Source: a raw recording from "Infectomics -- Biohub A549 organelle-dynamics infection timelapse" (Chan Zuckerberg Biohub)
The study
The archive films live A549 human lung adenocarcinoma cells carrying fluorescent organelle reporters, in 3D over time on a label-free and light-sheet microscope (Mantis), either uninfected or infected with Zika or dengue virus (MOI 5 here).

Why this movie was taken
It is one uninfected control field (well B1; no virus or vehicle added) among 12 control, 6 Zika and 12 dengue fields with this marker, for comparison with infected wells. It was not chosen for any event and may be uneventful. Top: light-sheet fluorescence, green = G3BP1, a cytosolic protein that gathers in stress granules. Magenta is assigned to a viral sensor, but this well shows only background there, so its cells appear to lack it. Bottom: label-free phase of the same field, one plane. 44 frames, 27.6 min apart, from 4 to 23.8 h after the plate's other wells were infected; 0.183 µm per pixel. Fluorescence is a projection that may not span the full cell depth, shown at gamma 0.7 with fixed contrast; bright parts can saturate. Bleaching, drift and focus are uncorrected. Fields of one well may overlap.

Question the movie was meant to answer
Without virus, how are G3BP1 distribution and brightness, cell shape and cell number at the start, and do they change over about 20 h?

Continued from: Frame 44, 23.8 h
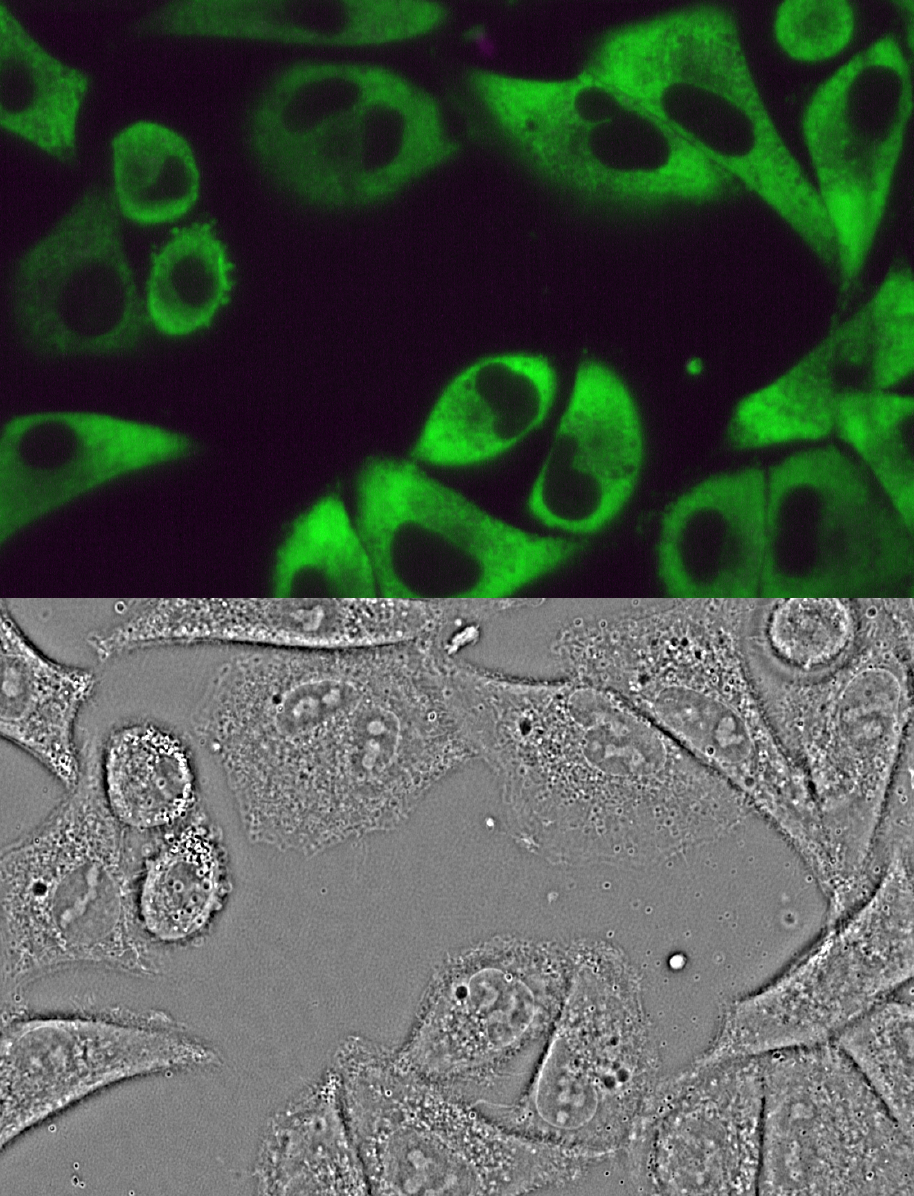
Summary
G3BP1 is an RNA-binding protein that condenses into stress granules when translation initiation stalls. In these uninfected A549 cells it stays dispersed in the cytoplasm and outside interphase nuclei for about 20 h while the cells crawl, remodel contacts and divide. By 5.4 h the left-edge cell has polarised, while other cells ruffle transiently; from 5.8 h the large lower cell gains G3BP1-free vacuoles, probably macropinosomes, that arrive large and shrink. Contacts open and close repeatedly, as in the bright pair's cleft.

Three cells enter mitosis. Each rounds up and G3BP1 enters its nuclear area, consistent with nuclear envelope breakdown. The first forms two daughters by 11.8 h but looks like one binucleate cell from about 14.1 h. The left pair's droplet-rich cell divides by 19.2 h, and its daughters remain round to the end. The large lower cell reaches probable metaphase at 20.1 h, divides by 20.6 h, and its daughters spread with clear nuclei by 23.8 h. One upper cell stays round from 10.4 h with a persistently G3BP1-poor centre, probably an intact nucleus, and neither divides nor visibly breaks up.

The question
Largely answered for this field. At 4.0 h about 18 cells, many cut by the edge, form small spread groups; G3BP1 is diffuse and cytoplasmic, and brightness varies several-fold. At 10.4, 16.0 and 23.8 h that distribution persists, with only isolated specks; the exception is mitosis, when G3BP1 enters the former nuclear area (11.4, 18.7, 20.1 h). This is clear for large granules, since cells in a dengue-infected well of the same experiment show bright, round G3BP1 foci of a kind missing here; it is less so for small or out-of-plane ones. Shape changes are also clear. About 20 cells are present at the end, but edge crossing and the apparent failed division blur net growth. Mean brightness falls about 18% by 8.1 h, partly recovers, and ends about 20% down. Fields in other wells, infected or not, follow nearly the same course, so bleaching or illumination is the likely cause; early saturation hides part of the fall. Two other control fields lacked obvious granules too, but three fields cannot represent all twelve controls.

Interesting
1. The first divided cell probably becomes binucleate by furrow regression: daughters separate at 11.8 h, then two nuclei share one outline to 23.8 h, with no boundary in phase. Moderately confident, since overlap in height is possible. This could add to A549's ploidy variation, or reflect light stress. Test with membrane and midbody markers in 3D, at varied light doses.

2. The large lower cell's vacuoles suggest macropinocytosis, possibly driven by mutant KRAS. Vacuoles about 3 µm wide appear within one frame interval at 5.8 and 10.4 h, then shrink to about 2 µm over one to two hours, as macropinosomes do when they lose fluid (in macrophages, PMC9630563). Moderately confident; fusion or swollen endosomes remain possible, not every ruffle is followed by a vacuole, and closure was never resolved. Test with fluorescent 70-kDa dextran, the inhibitor EIPA, and KRAS knockdown.

3. Recovery after division varies: the lower group's daughters flatten within an hour, while the left pair's stay round for over 4.5 h, the lower one knobbly from 22.4 h. Another field of the same well also holds daughters that stay compact for hours without dying, so slow spreading is not unique to this pair. The delay is clear, its cause is not: weak adhesion, light damage or early apoptosis. Test with a caspase reporter, adhesion markers, longer imaging and varied light doses.

